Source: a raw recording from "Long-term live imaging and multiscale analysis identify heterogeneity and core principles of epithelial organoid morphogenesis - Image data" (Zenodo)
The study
The authors seeded patient-derived human cholangiocarcinoma (bile duct cancer) organoids and adult mouse pancreas organoids as cell clusters in matrix gel, and imaged many in parallel for up to seven days to measure behaviour of single cells, individual organoids and whole cultures.

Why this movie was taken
It is one of a collection of long-term recordings made to document how organoids behave; no treatments were compared. This one shows untreated human organoids in a FEP-foil cuvette, with temperature and CO2 control. Green: LifeAct-mCherry (F-actin). Magenta: H2B-eGFP (nuclei, chromatin). Overlap looks white. Light-sheet microscopy, 20x/1.0; 97 frames, 30 min apart, 0 to 48 h from the first frame; time since seeding unknown. Medium was exchanged about every 48 h, at unknown times. Scale 0.50 µm per pixel as shown, so the field is about 277 by 252 µm. It is a maximum projection cropped in space and time by the authors, so near and far walls and neighbouring objects overlap and depth is lost. There is no drift correction; the whole field jumps at 17, 22.5, 31.5, 37 and 44.5 h (frames 35, 46, 64, 75, 90), inferred to be holder movement.

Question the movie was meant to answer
How do the organoids and their cells behave over time, and does behaviour differ between neighbouring organoids? The specific question for this file is not stated.

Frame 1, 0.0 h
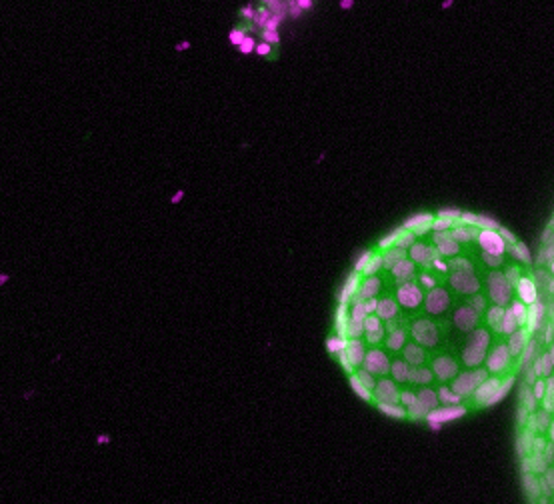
These are bile duct cancer organoids: closed cysts of tumour epithelium, normally one cell thick, with basal sides against the gel and apical sides facing a fluid-filled lumen. In cholangiocyte-type cysts generally, ion transport draws water inward, tight junctions retain it, and actomyosin and the surrounding gel resist the pressure. Size therefore reflects the balance of proliferation, secretion, leakage and cell loss. With H2B reporting chromatin and LifeAct reporting F-actin, the recording can follow division, death and wall mechanics over two days, and whether neighbours behave alike.

The central organoid is an intact, probably inflated cyst about 100 µm across: its outline is nearly circular, and rim nuclei are flattened along the wall. They lie outside a strong F-actin band, as expected if the actin-rich apical cortex faces inward. The epithelium is proliferating, since two short, parallel chromatin bars mark a cell in late anaphase or telophase. Nuclei vary in size and H2B brightness, perhaps from aneuploidy or uneven reporter expression. One or two nuclei bulge from the outer surface.

A much larger organoid abuts it, though projection cannot prove contact. The ragged cluster above has compact, bright nuclei and little organised actin, so it is probably dying or failed to form a cyst; the scattered chromatin specks are probably remnants of dead cells.

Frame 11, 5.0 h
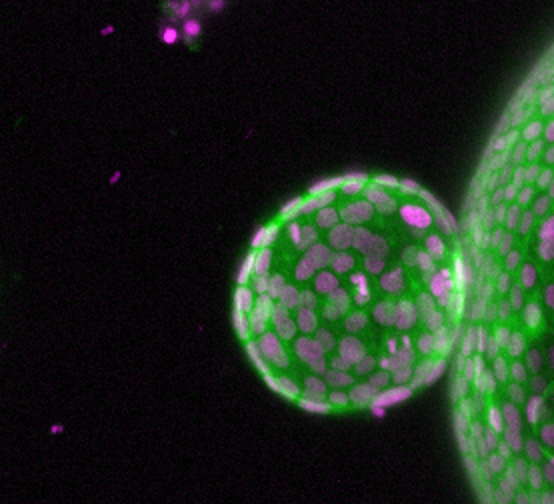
The central cyst is inflating fast, probably mainly by lumen filling. It widens from about 96 by 104 to 113 by 120 µm while staying round, with its F-actin rim unbroken. If it is roughly spheroidal, its volume has risen by half or slightly more in 5 h, although the lumen is not measured directly. The larger organoid may push it, but only weakly: the contact edge advances about 33 µm and drift alone would explain about 27 µm. Two specks about equally far from the cyst move 38 and 31 µm according to their height in the field, which fits a turning or tilting sample better than gel compression.

The wall keeps adding cells as it stretches. The nucleus that bulged basally on the free side at 0 h becomes a plate across the wall by 1.5 h, stays so until 2.5 h and splits along the wall by 3 h, so the bulge was a rounded mitotic cell and not one leaving. A face-on cell is condensed from 1 to 2.5 h and separates only at 3 h, so some mitoses last about two hours. Other pairs separate at 2 to 2.5 h and 5 h, so divisions are scattered and asynchronous. Near the contact, a nucleus has small chromatin satellites from 3 h, either micronuclei or early death fragments.

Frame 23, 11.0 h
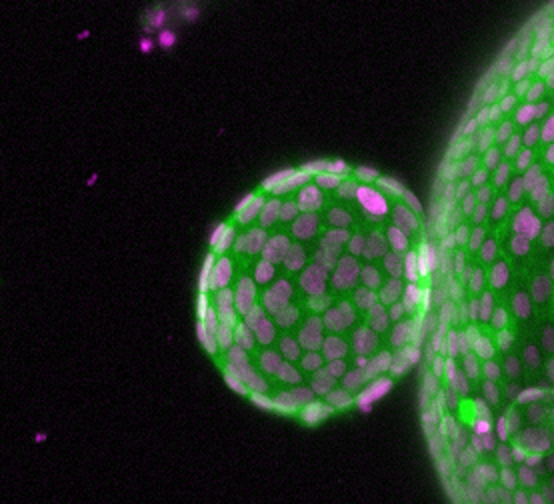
The central cyst's expansion has slowed and become directional. Across the contact axis it stays near 113 µm, while along the contact it lengthens from about 120 to 129 µm, so its estimated volume rises only about a tenth in 6 h, against half or more in the first 5 h. Lumen filling probably continues more slowly against leakage, wall tension and gel resistance, and the larger organoid may confine it on one side, since the contact side is flattened. The F-actin rim stays unbroken. Debris at this height moves about 10 µm and the contact edge about 18 µm, so drift explains roughly half the shift and some pushing remains possible.

Divisions continue: sister chromatin separates at 5.5 and 6.5 h, parallel bars mark an anaphase at 7.5 h, and a late pair is clear at 9.5 h. A cell protrudes basally from 8.5 h, holds bar-like chromatin across the wall at 10 h and is already sinking back by 11 h, which suggests mitotic rounding rather than exit. The older outer body on the same side persists, so it is not mitotic.

In the larger organoid, a compact F-actin-rich body beside condensed chromatin at 11 h suggests a dying cell. A small cyst comes into view over it, in front of, behind or inside it, and a metaphase plate spans its wall at 10 to 10.5 h.

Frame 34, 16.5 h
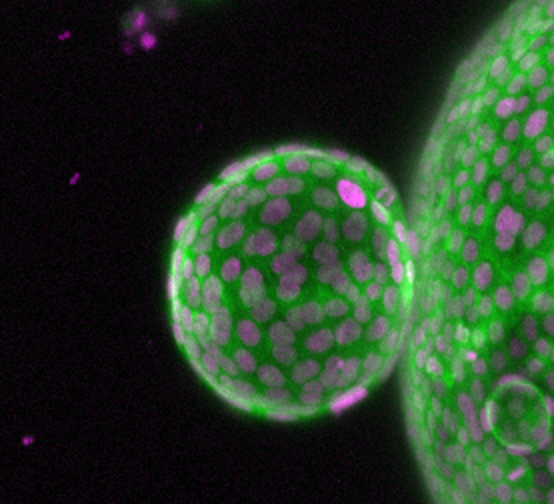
The central cyst is expanding faster again, now in both directions. It changes little until about 13 h, then grows to roughly 121 by 137 µm by 16.5 h, from about 116 by 130 µm, so the earlier slowdown was not a stable balance. Lumen filling probably outpaces leakage, while the F-actin rim stays unbroken. Debris shifts about as far as the larger organoid's nearest edge, so whole-field drift explains the displacement here.

Division keeps supplying wall cells. A metaphase plate is visible at 12 h, separating chromatin at two sites at 13 h, another plate at 14 h and parallel bars near the contact at 16.5 h. At 13 h, the bars at the rim stand across the wall, so the sisters separate along it and can both stay in the epithelium. The earlier basal bulge has flattened by 12 h and another comes and goes at 12.5 to 13 h, which favours mitotic rounding over cell exit.

In the larger organoid, the dying cell's F-actin-rich body is gone by 11.5 h, when a dense chromatin ball lies at the small cyst's edge; by 12 h that has gone too, so the remains were probably expelled. A second dense chromatin ball appears at 15.5 h. The small cyst has nuclei outside an F-actin ring, suggesting the same polarity.

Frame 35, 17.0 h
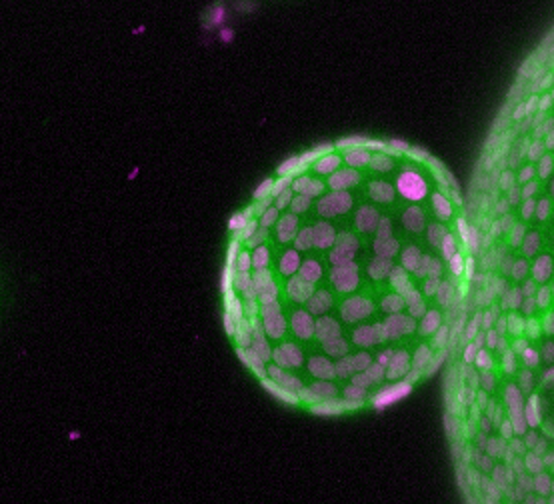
The organoids show no clear change of state over this half hour. The large displacement comes from the inferred holder movement, not migration or pushing, since debris, the dying cluster and both organoids all shift the same way. They shift by unequal amounts, and some overlapping nuclei in the central cyst separate, which suggests a slight tilt. Altered nuclear neighbours therefore do not show cell rearrangement. The cyst stays near 124 by 137 µm with its F-actin rim unbroken, so lumen pressure and barrier probably held through the disturbance.

On the free side, a previously flat rim nucleus now protrudes basally, with a small, compact H2B-bright spot at its outer edge. This could be mitotic rounding, as earlier transient bulges suggested, or early death. The tilt may also have exposed it. The brightest nucleus looks rounder and more mottled, possibly early prophase or simply a new viewing angle. The parallel chromatin bars near the contact are no longer distinguishable, so the outcome of that division cannot be read.

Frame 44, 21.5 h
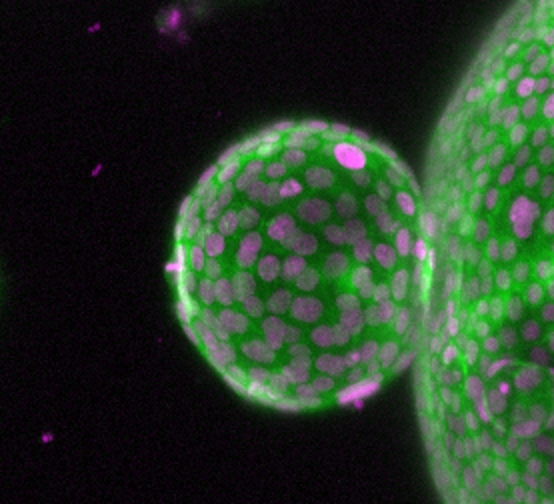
The central cyst is adding cells in scattered divisions while it inflates slowly. One cell can be followed: its chromatin is condensing at 18 h, splits into two bars by 18.5 h, remains a separated pair at 19 h, and is no longer distinct by 20 h. Other plates or separating pairs appear at 18.5, 19, 20 and 20.5 h. At 18.5 and 21.5 h, plates in basally bulging cells stand across the wall, so their spindles probably lie along it, keeping both daughters in the epithelium. The 17 h bulge has flattened by 18 h, so lasting cell exit is unlikely. The cyst reaches about 127 by 144 µm with its F-actin rim unbroken. Its brightest nucleus stays uncondensed, which argues against the prophase suggested at 17 h.

The small cyst over the larger organoid is losing its boundary. Its F-actin ring is complete at 18.5 h, then thins and becomes discontinuous by 21.5 h without shrinking, while nuclei once flattened against it look rounder. It may be opening into the larger organoid, or its wall may be turning face-on. A dense chromatin ball, present since 15.5 h, moves across this region, probably the remains of a dead cell. The giant lobed nucleus, seen before the holder movement, returns to view, perhaps polyploid or several overlapping nuclei. Debris shifts too, so drift explains much of the displacement.

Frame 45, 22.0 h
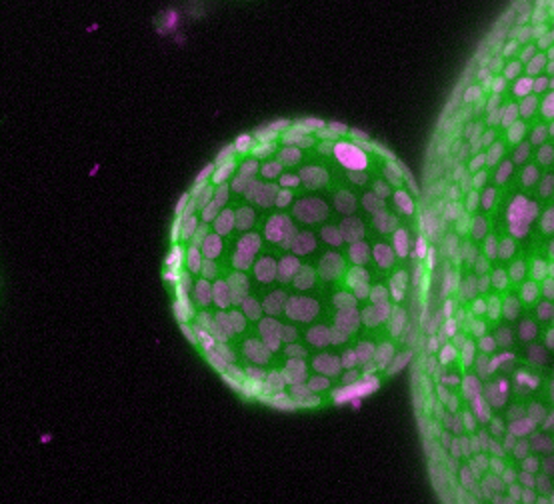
The divisions in the central cyst are now completing within the wall, which supports the spindle orientation inferred at 21.5 h. The plate that stood across the free-side rim has split into two compact chromatin masses about 9 µm apart along the wall. The cell therefore went from metaphase to late anaphase or telophase within half an hour. Both sisters still sit in a shallow basal bulge outside the F-actin band, so neither has visibly left the epithelium.

A second cell, seen face-on, probably divided at the same pace: its condensed, irregular chromatin is replaced by two small nuclei a similar distance apart. The lower one is already dimmer and rounder, perhaps decondensing.

New compact or irregular chromatin appears at two other rim sites, and in a nucleus in the region of the small cyst, probably cells entering mitosis, though early death could look similar.

The F-actin rim stays unbroken through these divisions, so the barrier probably holds. Any growth is too small to separate from drift.

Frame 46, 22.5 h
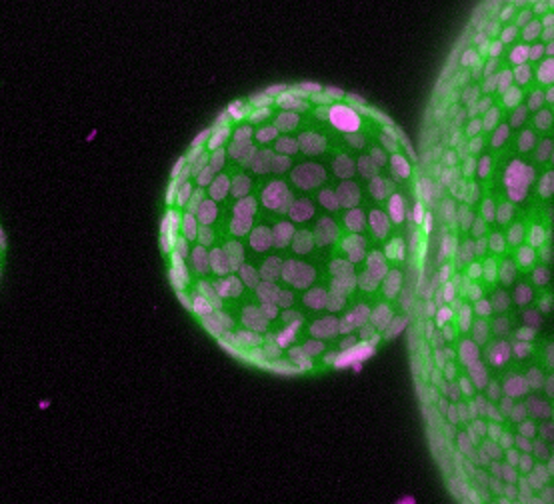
The two divisions seen at 22 h have finished, and the daughters are rebuilding interphase nuclei within the epithelium. On the free side the compact sister masses are gone, the basal bulge has flattened, and only elongated, less condensed nuclei lie along the rim. The face-on pair has swollen into dimmer ovals. Decondensation and re-flattening therefore took about half an hour.

New divisions replace them. The compact rim nucleus now forms a plate across the wall, confirming mitotic entry there and again predicting daughters side by side. A second, face-on plate lies in the lower wall and a smaller one on the lower free side, where chromatin had looked ordinary. The other irregular rim nucleus is now round, bright and mottled, so it is probably still in early mitosis.

Debris and both organoids shift almost together, consistent with holder movement rather than migration. The cyst's size is unchanged and its F-actin rim unbroken. The small cyst's ring, already broken at 22 h, is gone, and rounded nuclei lie where it stood. Because the ring weakened before the holder moved, the changed view is not the whole explanation; the small cyst has probably opened into or fused with the larger organoid, though projection hides the join. In pancreatic and MDCK spheres, rising luminal pressure drives such lumen fusion [PMC12238380].

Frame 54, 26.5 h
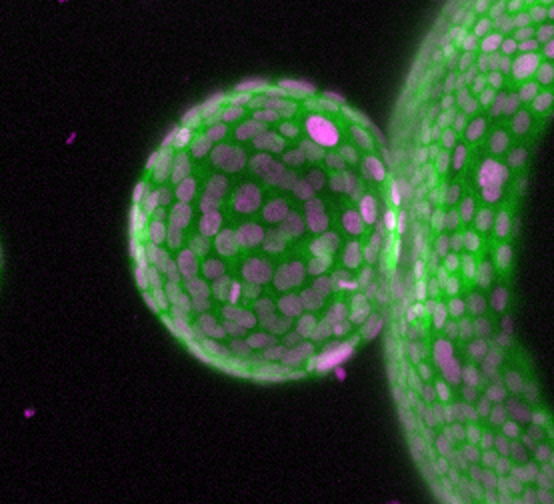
The central cyst keeps inflating slowly while scattered divisions add wall cells: it grows from about 130 by 145 to 132 by 150 µm, with its F-actin rim unbroken, so lumen pressure and barrier probably hold.

The upper free-side plate cell remains a rounded basal bulge with condensed chromatin from 23 to 24 h, pales by 24.5 h and is flat by 25 h. It therefore probably spent about two hours in mitosis; no separated sisters are seen, so they may have parted along the line of sight. The mottled nucleus lower on the free side becomes compact at 23 h and is two masses by 23.5 h, confirming its division. Separating bars also appear at 23 and 25 h. A face-on plate at 23.5 and 24 h gives way to two pale nuclei at 24.5 h. Another plate persists from 25.5 to 26.5 h without splitting, so metaphase can last at least an hour, and one more lies nearer the contact.

The larger organoid shows separating bars at 23.5 h and a plate at 24 h, in and beside the region where the small cyst was, so proliferation is shared. The dark area inside it mostly comes into view as the field drifts. Its border lacks a flattened, edge-on wall, so it is probably lumen where the wall leaves the imaged depth, rather than collapse.

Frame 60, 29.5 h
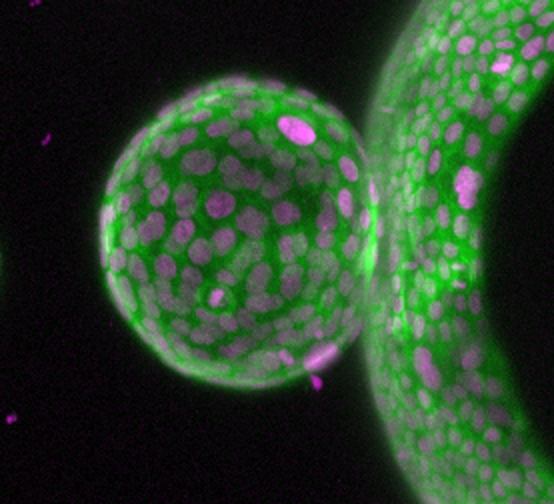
One cell in the central cyst is held in metaphase while its neighbours divide around it. Its chromatin plate, already present at 25.5 h, is still unsplit at 29 h, inside a rounded F-actin cortex. The second plate at 26.5 h is gone by 27 h. The spindle checkpoint is probably blocking anaphase because some chromosomes lack stable attachment, a common problem in aneuploid cells. By 29.5 h the chromatin is blockier, perhaps from plate tilt, lost alignment or early anaphase, so the outcome is open.

Elsewhere the wall keeps dividing: separating chromatin appears near the upper free side at 27.5 h and at the free-side rim and near the contact at 28.5 h. The cyst reaches about 136 by 154 µm with its F-actin rim unbroken, so slow lumen filling probably continues.

In the larger organoid, a large smooth nucleus at 27.5 h is already condensed by 28 h and stays irregular and compact to 29.5 h without forming a clear plate. It has probably entered mitosis and is delayed before its chromosomes align. Separated bars mark an anaphase elsewhere at 29.5 h. Debris shifts similarly, indicating mostly drift.

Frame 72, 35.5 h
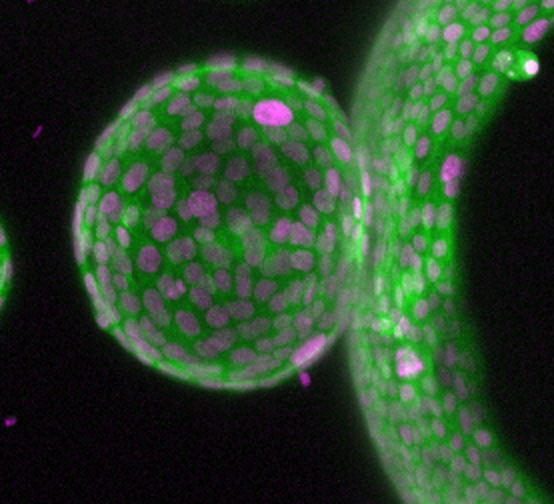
The larger organoid is losing an abnormal cell. Its large nucleus, condensed since 28 h, stays condensed until 33 h, and bright F-actin bodies appear beside it at 32 to 32.5 h. By 33.5 h it is replaced by actin-rich round bodies and one dense chromatin ball. The cell probably stalled in mitosis for about 5 h and died, although death from another cause cannot be excluded; cells held in mitosis by spindle poisons can die in the same way [PMC6450912]. The remains shift toward the lumen relative to nearby nuclei, suggesting apical extrusion, but projection hides depth. A second large nucleus becomes compact and irregular within half an hour, by 35.5 h, possibly entering mitosis.

In the central cyst, the delayed plate is still unsplit at 30 h, after at least 4.5 h, and by 30.5 h gives way to two small, pale nuclei flanking bright F-actin, so that cell has divided. New mitoses follow, with several bars at 33.5 and 34.5 h but few by 35.5 h; this clustering may be chance. The cyst grows to about 143 by 164 µm, roughly a fifth more estimated volume, with its F-actin rim unbroken. Continued lumen filling probably stretches the wall while division supplies cells.

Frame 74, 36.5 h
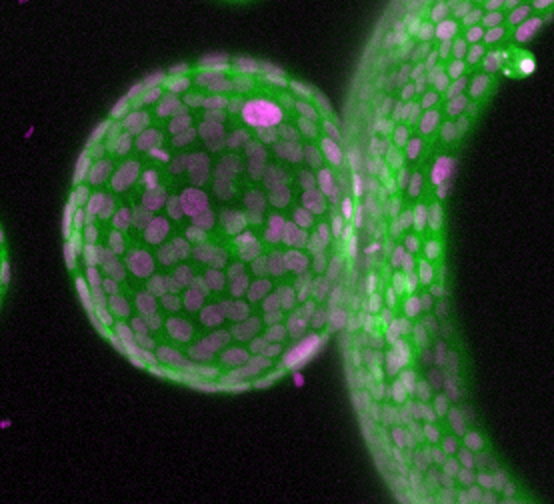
The large abnormal cell in the larger organoid has divided rather than died, supporting the mitotic entry suspected at 35.5 h. Its irregular chromatin separates by 36 h into two masses about 12 µm apart, one visibly bigger. By 36.5 h paler, larger nuclei occupy the area, so the daughters probably decondensed within half an hour. The size difference may reflect uneven chromosome segregation, although viewing angle could exaggerate it. The other abnormal cell's dense chromatin ball and actin-rich remains persist at the lumen edge, so large nuclei do not share one fate.

In the central cyst, irregular chromatin at 35.5 h resolves into separated sister bars by 36 h and is indistinct by 36.5 h. Two nearby chromatin masses condense at 36 h and become bars by 36.5 h; because these are not parallel, they are probably two metaphase cells rather than sisters. A new plate-like bar appears in the larger organoid near the contact. Two basal bulges have flattened, cyst size is essentially unchanged, and its F-actin rim remains unbroken.

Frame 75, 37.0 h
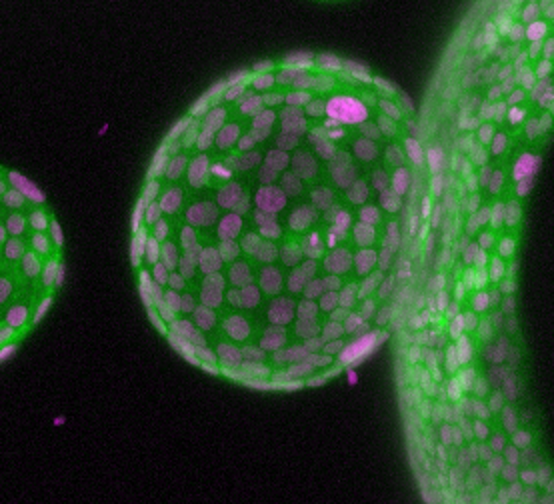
Holder movement dominates this half hour, but cell division carries on through it. Debris and organoids shift together, by more in the upper part of the field, which suggests a slight tilt or rotation rather than migration.

In the central cyst, the irregular chromatin seen inside a rounded F-actin cortex at 36.5 h is now two parallel bars about 9 µm apart, so that cell has segregated its chromosomes. A second, closer pair beside the brightest nucleus is probably in early anaphase; its earlier state may have been hidden. Of the two suspected metaphase plates only one remains distinct, and tilt makes it uncertain which.

In the larger organoid, an oval nucleus has become compact and notched, probably entering mitosis. Near the contact, small bright chromatin specks now surround an F-actin-rich patch where only pale nuclei were visible at 36.5 h, so a wall cell is probably breaking up, unless the tilt has merely exposed older remains. The plate near the contact is no longer distinguishable. The actin-rich dying remains at the lumen edge have left the field, so they were not necessarily cleared.

Cyst size and F-actin rim are essentially unchanged. More of a third organoid enters view, with flattened rim nuclei and no clear mitoses.

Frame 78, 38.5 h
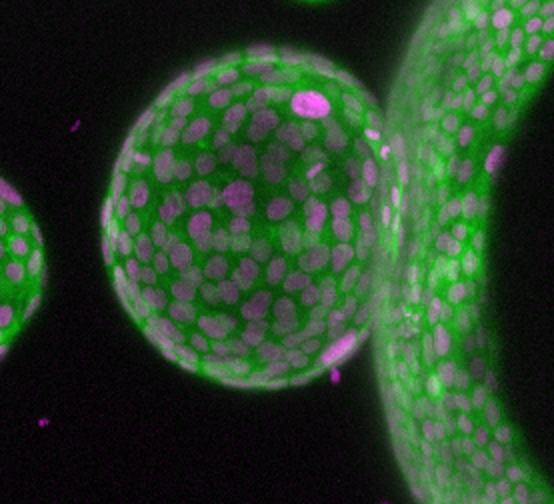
Division in the central cyst remains scattered and fast, and its products stay in the wall. All mitotic figures from 37 h are gone by 37.5 h, probably decondensed into interphase nuclei, although the lone plate's anaphase was not captured. A separating pair lies near the contact at 37.5 h and another on the lower free side at 38 h; each is indistinct half an hour later. Near the upper contact, a plate standing across the wall at 38 h becomes two compact masses about 11 µm apart along it by 38.5 h. This again fits a spindle lying in the epithelial plane, even beside the neighbouring organoid. A new face-on plate marks the next division.

In the larger organoid, the notched nucleus is replaced by two smaller ovals by 38 h, supporting the suspected mitosis. Chromatin specks persist near the contact, possibly dead-cell remnants.

The cyst enlarges by at most a few micrometres with its F-actin rim unbroken. Debris moves similarly, so most displacement is drift.

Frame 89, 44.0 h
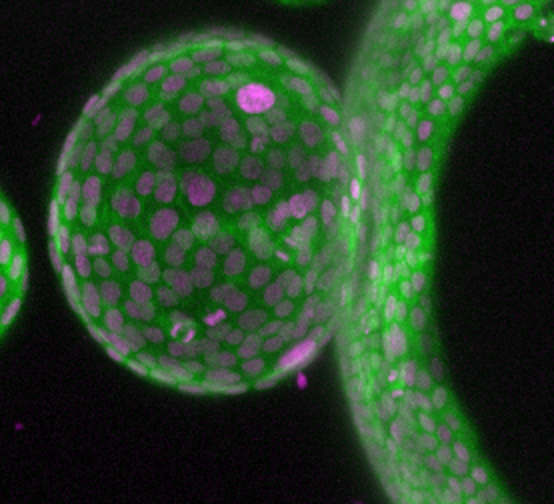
The central cyst is still inflating and is closing on its free-side neighbour. It grows from about 147 by 168 to 154 by 178 µm, probably about 15% more estimated volume, with its F-actin rim unbroken, so lumen filling still appears to exceed leakage. The gel gap to the third organoid shrinks from about 28 to 11 µm. Over the same time the cyst's free edge advances about 27 µm, while debris at that height moves about 16 µm and the third organoid's edge only 8 or 9 µm. Drift alone therefore cannot close the gap: the cyst's growth supplies most of the rest, and the third organoid's lag may reflect its own expansion. The contact edge moves about 20 µm, little more than the debris, so pushing by the larger organoid adds at most a few micrometres.

Wall cells keep dividing: star-like chromatin at 40.5 h becomes parallel bars by 41 h, and a plate at 43.5 h is probably the separated pair at 44 h. Another pair sits inside a rounded F-actin cortex at 44 h, beside a metaphase plate.

In the larger organoid, compact chromatin pairs suggest continuing division, and the chromatin specks near the contact persist. Actin-rich material with chromatin fragments appears at its lumen edge, perhaps the earlier dying remains returning to view.

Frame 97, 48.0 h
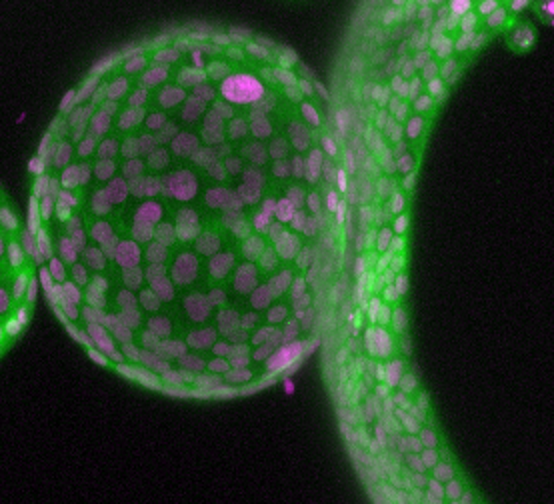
The central cyst and the third organoid now meet, at least in projection. Their gap closes to about 3 µm by 46.5 h and is under 2 µm by 47.5 h. After the holder jump, debris and the cyst's near edge drift similarly, but the third organoid's edge barely follows, so its own expansion probably closes much of the gap. Both rims remain distinct, without visible fusion. The cyst reaches about 157 by 185 µm with its F-actin rim unbroken, lengthening as steadily as before, so lumen filling probably continues. In the third organoid, one nucleus condenses by 47.5 h and looks split or irregular at 48 h, probably its first visible mitosis, although early death could look similar.

Division persists in the central cyst: the 44 h pair and plate have resolved by 44.5 h, and separating chromatin at 47.5 h is indistinct by 48 h. One plate near the third organoid stays unsplit from 45 to 47.5 h, another metaphase delay; at 48 h its chromatin is irregular within bright F-actin, outcome open.

In the larger organoid, an actin-rich body with chromatin specks persists within the wall, probably a dying cell not yet cleared. At its lumen edge a cell rounds up from 45.5 h and by 48 h stands out into the lumen, actin-ringed, about 16 µm across and with mottled chromatin, probably being shed apically.

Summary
Each cyst is a pressurised epithelial shell. Its cells probably pump fluid into a sealed lumen, while actomyosin and gel resist the pressure and division supplies wall cells. The central organoid grew from about 96 by 104 µm at 0 h to 157 by 185 µm at 48 h. If it is roughly spheroidal, its volume rose four- to fivefold and its surface nearly threefold. Nuclei near its centre kept about the same density in projection (roughly 70–80 per 10,000 µm²), so division kept pace with stretching. Growth was fast until 5 h, slow until about 13 h, when it lengthened along the contact but hardly widened, and then steady to the end. The F-actin rim stayed unbroken and no collapse was seen.

Divisions were scattered and asynchronous; many went from plate to separated chromatin within half an hour, with daughters staying in the wall. The larger organoid also divided. It lost a large, abnormal cell at 33–33.5 h after about 5 h with condensed chromatin, and other cells died at 11 h and probably about 37 h. A small cyst lying over it lost its F-actin ring between about 20 and 22.5 h and probably opened into it or fused with it. Central and third organoids met in projection by 47.5 h without visible fusion. Whole-field drift and holder jumps explain most displacement; debris moves by different amounts according to its height in the field during jumps and drift alike, so those differences do not show gel compression.

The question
Partly answered. Over time, the central organoid combines inflation with sustained division and no confirmed death, although small chromatin bodies persist in and on its wall (0, 5, 26.5 and 48 h; divisions at 21.5–22.5 and 36–38.5 h). Neighbours do differ. The larger organoid divides too, but contains more very large nuclei and dying, actin-rich remains (11, 28–37 and 45–48 h). The ragged cluster never forms a cyst while in view (0–22 h). The third organoid probably expands (44–48 h), with one probable mitosis at 47.5–48 h. Other recordings of the same culture show behaviours absent from the central cyst: one organoid repeatedly inflates and shrinks, and two touching organoids merge into one. These contrasts remain weak: only the central cyst is seen whole, drift changes which parts are sampled, projection hides depth and lumen volume, and there is one organoid of each kind. Medium-exchange times are unknown, so the slow phase cannot be linked to feeding.

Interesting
1. The brightest nucleus in the central cyst apparently never divides, yet its outline grows from about 16 by 9 µm at 2 h to 19 by 13 µm at 48 h, nearly doubling its projected area. It may be endoreplicating or arrested, or merely flattening or turning toward the viewer. Its persistence is fairly certain; the cause is not. Volumetric H2B measurement, a FUCCI cell-cycle reporter and EdU labelling would separate these.

2. Some mitoses are prolonged, with different outcomes: one central plate lasts from 25.5 to 30 h and then divides, another lasts from 45 to 47.5 h or longer, and the large cell in the neighbour stays condensed from 28 to 33 h and dies. Checkpoint delay from chromosome errors is plausible, moderately sure. Imaging every 2 min, kinetochore markers and an MPS1 inhibitor, which should shorten the delay, would test it.

3. Several rim cells bulge basally while in mitosis (0–3, 8.5–11.5 and 21.5–24.5 h), although mitotic cells in many epithelia round apically. Lumen pressure may push softening cells outward. The bulges are clear, the cause speculative. Puncturing the lumen or inhibiting secretion should reduce them; plate orientation should be measured in full 3D stacks.

